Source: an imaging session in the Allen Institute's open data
# A visual cortex that answers its own eye movements more than a change of picture

This mouse had nothing to do for an hour but watch familiar pictures, and it spent the time starting and stopping on its wheel. Its eye took part in the routine. It often jumped sideways as the mouse set off, and jumped back a few seconds after the mouse halted. These jumps, called saccades, drove the excitatory cells of primary visual cortex harder than a change of picture did. They worked on a blank screen, and a few cells near the surface responded to little else. Between jumps, the position of the eye largely decided which cells represented a picture.

Next door, at one depth of a higher visual area, most of the busiest cells did something different again. Every picture switched them off.

## The circuit and the animal

Primary visual cortex (V1) receives the retinal image through the thalamus and passes it to higher areas, among them the lateromedial area (LM). Both also receive signals about arousal and movement. An animal needs such signals, because the image on its retina changes both when the world moves and when the eye does.

The recording, from the Allen Institute's Visual Behavior project, followed 655 excitatory neurons in a head-fixed, five-month-old male mouse carrying the calcium indicator GCaMP6f. There were 389 cells in V1, at depths of 79, 167, 273 and 377 µm, and 266 in LM, at 79, 169 and 265 µm. Each was sampled about 11 times a second. "Activity" below means calcium events, an indirect measure of firing that favours bursts.

The mouse had been trained to report changes among eight natural pictures and had met them in 32 earlier sessions. On this day it watched passively, without reward. A picture flashed for a quarter of a second every three quarters of a second, and typically changed after 12 flashes. About 4% of flashes were omitted. Five minutes of gray screen came before and after this hour. The cells coded the pictures in the usual sparse way: 46% in V1 and 47% in LM distinguished among them, typically favouring just one.

The mouse ran for 55% of the hour, in bouts of about six seconds. Its eye moved between two broad horizontal positions, one typical of running and one of rest. I call a jump toward the running position "outbound" and a jump the other way a "return". There were 198 clearly measured outbound saccades and 199 returns. An outbound saccade accompanied 58% of well-tracked starts from rest, leading the wheel by about 0.08 seconds. Returns made at rest came a median of 2.5 seconds after the stop. Saccades were not locked to the rhythm of the flashes, so their effects can be separated from those of the pictures.

## Saccades, and the starts that go with them, excite half of the V1 cells

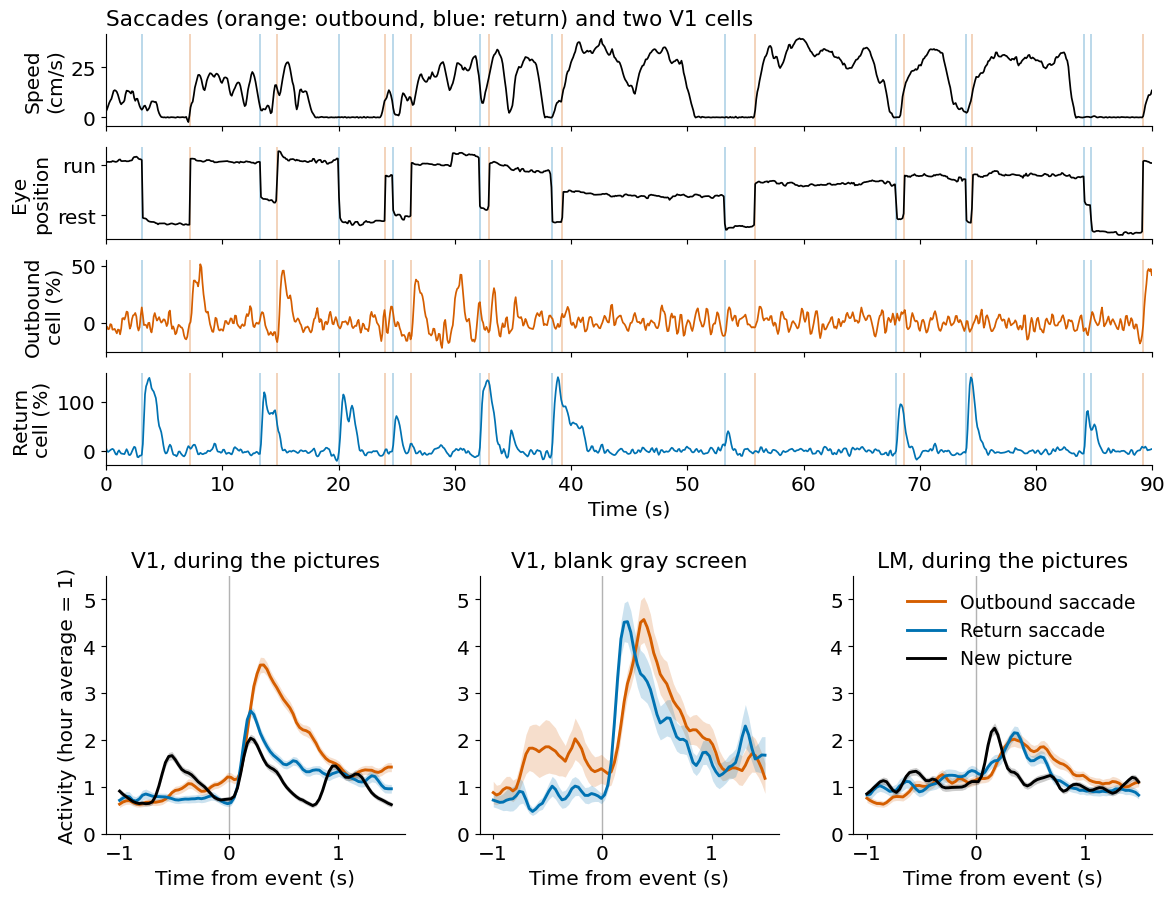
The top of the figure shows 90 seconds of behaviour with the fluorescence of two V1 cells, each of which follows one direction of saccade. Below are the averages of all cells. In the 0.6 seconds after an outbound saccade, V1 activity was 2.6 times its average for the hour. After a return it was 1.7 times the average. A change of picture raised it to only 1.4, and a repeated picture to 1.1. LM was more even-handed, reaching 1.6 after either saccade and 1.4 after a change.

Saccades excited 54% of V1 cells and 23% of LM cells more than randomly shifted times did. The gap remained among the most active cells, where responses are easiest to detect (63% against 35%). Most responses were occasional: the typical excited V1 cell fired detectably after 8% of its preferred saccades, against 1% just before them. In V1, picture-selective cells were no more or less likely than others to respond to saccades.

Running explains part of the burst, and part of that count. Starts without a saccade raised V1 activity to 1.6 times the average, whereas equally brisk starts with one raised it to 2.6. Returns, which mostly came at rest, excited only 18% of V1 cells. But those made while the wheel stayed still tripled V1 activity, from 0.5 to 1.6, whereas a change of picture in the still mouse gave 0.8.

The brain shifted slightly with saccades, which could mimic a response. However, moments with closely matched sideways shifts and no saccade left V1 at 1.0 for return-like shifts and at 1.6 for outbound-like ones, the same as a plain start. Saccades with small and large brain shifts gave nearly equal responses. The return response therefore belongs to the saccade, while the outbound response mixes the saccade with the act of setting off.

A survey of other Allen Institute recordings classed 9% of visual cortical neurons as saccade-responsive by a strict test, and 53% as modulated by a looser one (King and colleagues, eNeuro, 2023). Electrodes in V1 found about 58% modulated (Miura and Scanziani, Nature, 2022). The present figure therefore need not mean that this cortex is abnormal. Hundreds of stereotyped saccades make even weak responses visible. The probable source is a movement signal added to the visual input, as the next finding suggests.

## The signal has a direction and needs no picture

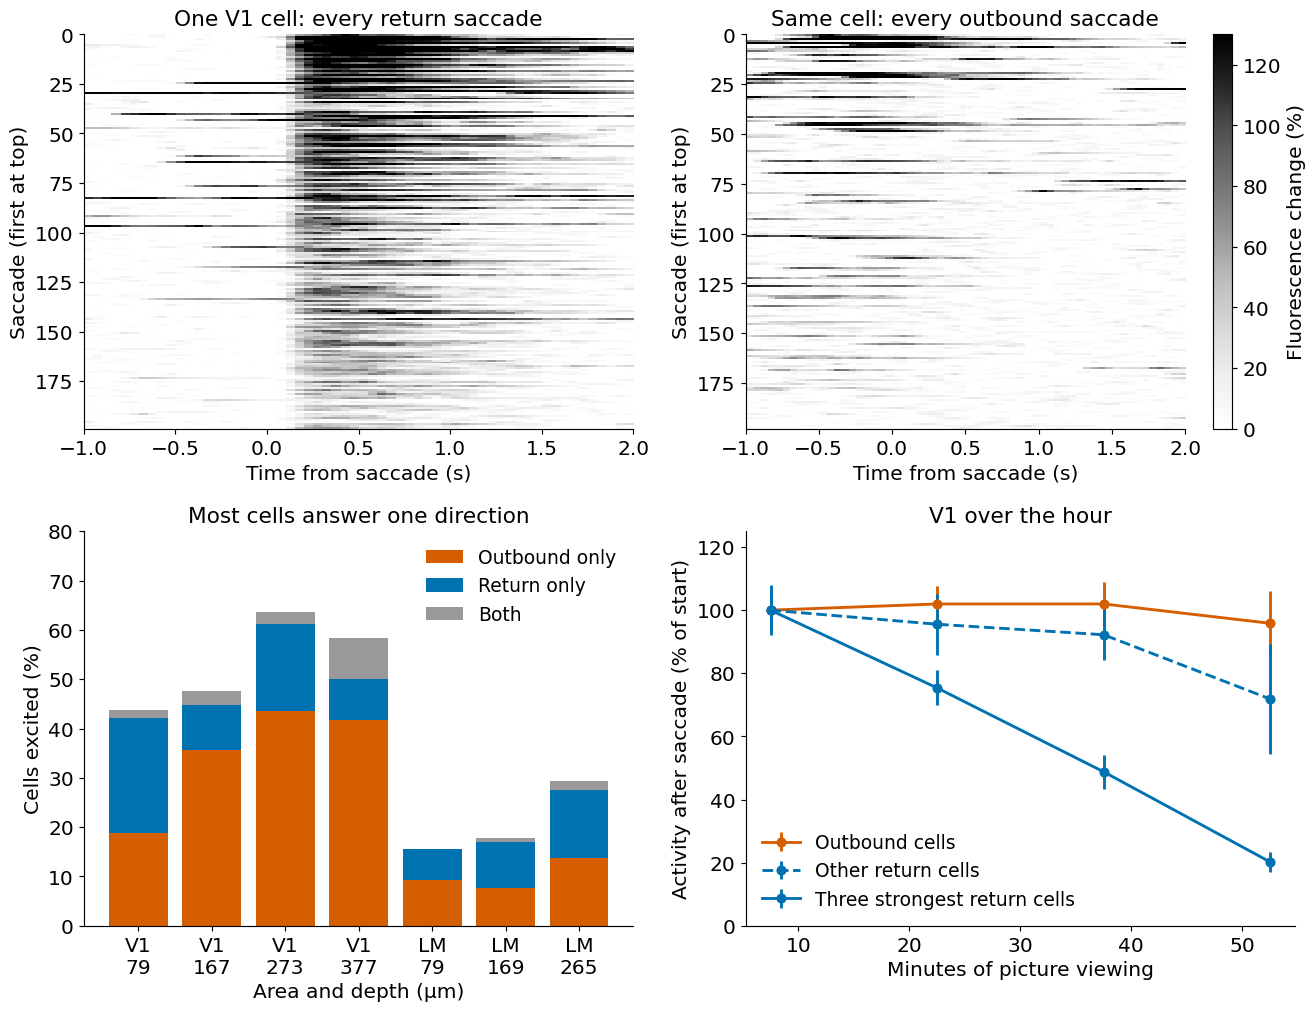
Few cells responded detectably to both directions, as the lower left panel shows. In V1, 142 cells responded only to outbound saccades, 59 only to returns and 10 to both. Compared directly, the two directions differed significantly in 123 of these 211 cells. The population pattern identified the direction of a held-out saccade 98% of the time in V1 and 93% in LM. Setting off contributes, since about 80% of starts without a saccade also read as outbound. But for clear saccades made in mid-run, V1 still scored 96%, whereas wheel speed alone gave 70%.

Fluorescence in return-preferring cells reached half its peak about 0.14 seconds after the saccade, and in outbound-preferring cells after about 0.21 seconds, less than one sample later. Neither group clearly led the eye.

A picture sweeping across the retina was not required. On the long gray screen, mostly in the opening minutes, both directions raised V1 activity to about three times the hour's average. The patterns measured during the pictures identified the direction of 59 of the 64 gray-screen saccades. During the hour itself, saccades made in the gaps between flashes worked at least as well as those made on a picture.

Miura and Scanziani showed that V1 keeps its direction-specific saccade responses when both retinas are silenced. They traced the signal to the pulvinar, a thalamic nucleus whose input enters the superficial layers. That pathway is the likeliest explanation here, but this session cannot prove it. A gray screen has edges, and these move on the retina.

The signal may also concern more than the eye. Head-fixed mice attempt to turn their heads when they make saccades (Meyer and colleagues, Current Biology, 2020). Here the small brain shifts themselves predicted saccade direction 96% of the time, which suggests a consistent bodily effort. With those shifts, speed, pupil size and elapsed time all discounted, only 18 V1 cells kept a demonstrable direction preference. That test is severe, because the movements are so tightly coupled. The cells are best described as reporting a gaze shift, including whatever the neck and body contribute.

## Three superficial cells carry much of the return signal, and then fade

The outbound response was spread fairly widely, with 19 cells supplying half of its total in V1. The return response was far more concentrated. Three well-separated cells at 79 µm supplied 44% of it. Without them, V1 rose from 0.7 to 1.3 after a return, ending no higher than after the average change of picture, and reached 2.0 on the gray screen.

These were the most remarkable cells in the session. They responded to 72–89% of return saccades and to only 6–12% of outbound ones, against a chance rate of 5%. The top panels above show one of them on every saccade. Their fluorescence rose by 45–69% on average, about ten times the rise in the surrounding mesh of axons and dendrites. Two of the three changed by less than 2% for even their best picture. Cells this shallow lie close to where pulvinar axons end, and my guess is that these three receive an unusually strong share of that input.

Their response also wore away (lower right). From the first quarter of the hour to the last, their activity after a return fell by 80%, although the saccades stayed about the same size. The fall was just as steep for saccades made at rest. Across V1 the outbound cells held steady, and the other return cells showed no significant trend. The three cells' own plane weakened too, though less: their neighbours' picture responses fell by about a third overall, and by about 15% during steady running.

Slow habituation of one strong input could produce this, but there are rivals. The three cells dimmed by 7–12% at baseline and their neighbours by 6%, so the plane may have bleached or drifted out of focus. The pupil widened by 23% over the hour, and eye tracking worsened, leaving only 13 measured returns in the last quarter. The fading is clear, and began during the opening gray screen, but its cause is open.

## Running sets how much cells fire, and gaze sets which cells fire

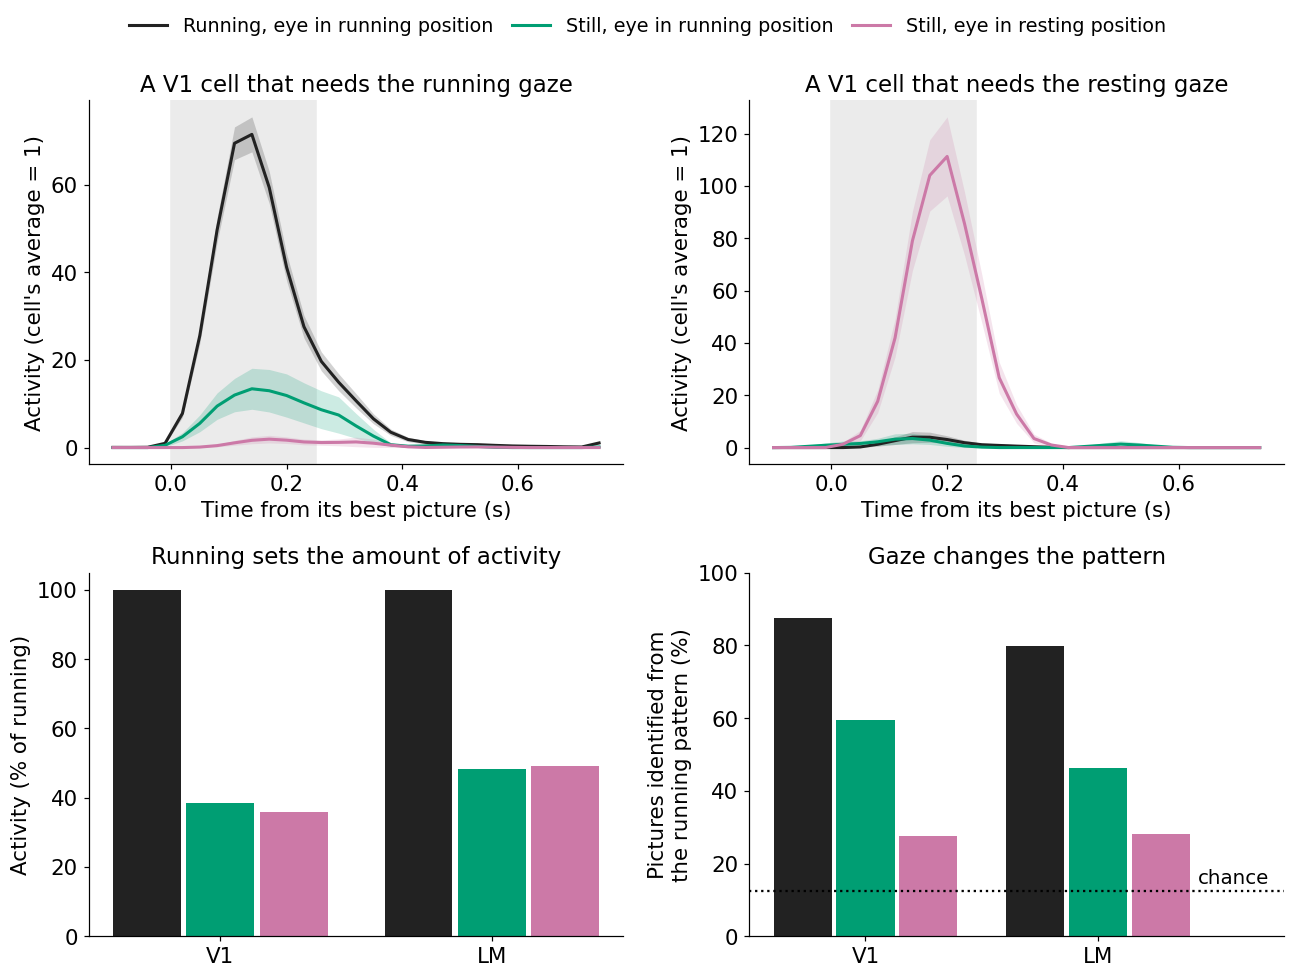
Because the eye often lingered in its running position after the mouse stopped, the session contains a natural experiment. Pictures arrived during running, during stillness with the same gaze, and during stillness with the resting gaze. Flashes close to a saccade are left out of this comparison.

With gaze held alike, running multiplied activity during the pictures by 2.6 in V1 and 2.1 in LM. At matched pupil size the factors were about 2.5 and 2.0, so arousal as read from the pupil explains little of the effect. In the still mouse, moving the eye hardly altered total activity.

It did rearrange that activity. The V1 pattern of picture preferences in the running mouse correlated at 0.56 with the pattern in the still mouse at the same gaze. Between the two gaze positions of the still mouse, the correlation was just 0.08. For comparison, separate trials within either still condition agreed at 0.57 and 0.76.

A readout built on the running patterns tells the same story. It identified 87% of held-out pictures during running and 59% during stillness with the same gaze. With the resting gaze it managed 28%, where chance is 12.5%. The gap survived matching for pupil size or for time since the mouse stopped. The information was still present, since a readout built on the resting gaze scored 63% there.

Single cells could be almost all-or-none. The cell at upper right responded to 61% of flashes of its picture with the eye at rest, and to 4–5% with the eye in the running position, whether or not the mouse ran. Judged against the wheel alone, it would have been mistaken for a cell suppressed by running.

The rearrangement was incomplete. Of the 25 V1 cells that were clearly selective both in running and at the resting gaze, 20 kept their favourite picture. On the 40 flashes when the mouse ran with its eye near the resting position, the running readout still scored 70%, so strong responses may partly overcome the shift.

Running is known to make visual responses more reliable (Christensen and Pillow, Nature Communications, 2022). The gaze effect probably has a simpler cause: each cell views a small patch of the retina, and a saccade puts a different part of the picture on that patch. LM cells generally view larger patches, and their pattern correlated somewhat better across gaze positions, at 0.26. Their readout nevertheless fell to the same 28%.

## Pictures silence most of the busiest cells of deep LM

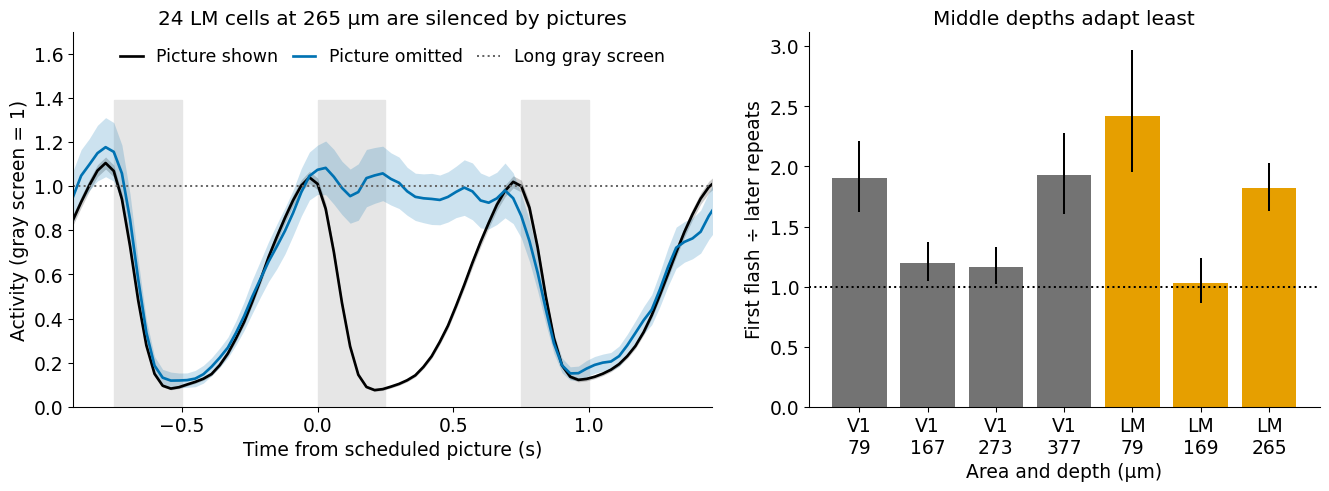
At 265 µm in LM, 24 of 116 cells (21%) were suppressed by the flashes, compared with 4% of cells in all the other planes. These 24 produced 51% of their plane's activity. Suppression is easier to see in busy cells, but even among highly active cells it was commoner here than in V1 (35% against 8%).

The left panel shows their rhythm, with the scheduled flashes shaded. Each picture cut their activity by 86%, with the trough about 0.2 seconds after onset, and the cut was as deep on held-out trials. All eight pictures worked, reducing activity by 79–92%, and running made no difference to the proportion. The cells then recovered through the gray interval and peaked just as the next picture was due.

That climb looks like anticipation, and omissions put the idea to a test. When the picture failed to appear, the group produced no extra burst and no further climb. The simplest account is that these cells are tonically active, that any picture recruits inhibition onto them, and that the inhibition takes about half a second to wear off. No prediction is needed.

The plateau in the figure matches the level held during minutes of gray screen, but only on average. Eight of the 24 cells were about twice as active or more during omissions as on the long gray screen, and seven were less than half as active. Some may therefore be sensitive to the rhythm, or rebound from inhibition. The plateau also rose, from about half the gray-screen level in the first quarter of the hour to 1.3 times it in the last, while that level was the same before and after. Each picture cut as deeply at the end as at the start, so what grew was the recovery between pictures.

Electrode recordings in this task also found no distinct response to omissions, although firing there kept ramping through them (Nitzan and Buzsáki, Science Advances, 2025). Suppression by familiar pictures is also known in one class of inhibitory neuron, the VIP cells (Garrett and colleagues, eLife, 2020). The cells here are genetically labelled as excitatory. Cell outlines in this plane were about 50% larger in area than in the plane above, so they may be layer 5 pyramidal cells despite the modest nominal depth. That assignment is a guess.

## Repetition weakens responses least at the middle depths

The right panel compares the first flash of a changed picture with its sixth and later flashes, with 95% intervals. At 79 µm the first flash evoked 1.9 times as much activity in V1 and 2.4 times as much in LM. At the middle depths the ratio was only 1.2 in V1 and 1.0 in LM. It rose again in the deepest planes, to 1.8 in LM and 1.9 in V1, although that V1 plane held only 12 cells.

The ratios were much the same during running alone, though at rest two of the middle planes reached 1.6. Changes did not provoke appreciably more saccades or faster running. The superficial LM value leaned on three cells and was 1.6 without them. With one field of view per depth, the profile could partly reflect the particular cells sampled.

This adaptation was quick. At 79 µm the ratio had dropped to 1.2 by the second flash in both areas. In superficial V1, a single omitted flash restored about half of the lost response to a cell's preferred picture. Such rapid loss and recovery suit short-term synaptic depression or lingering local inhibition, and do not require the mouse to be looking for changes. Over the hour, total V1 activity to repeated pictures fell by about 15%, and by just 3% during steady running.

## What this cortex was reporting

In this one mouse, the same picture on the screen produced very different cortical states. Running more than doubled the response, gaze changed the cells that carried it, and gaze shifts added a directional burst of their own. Wheel speed alone would have merged all three into a single effect of locomotion. My guess is that the burst tells downstream areas that the coming change of pattern was made by the animal, and in which direction it looked. Testing that would take saccades in darkness and silencing of the pulvinar, neither of which this session offers.

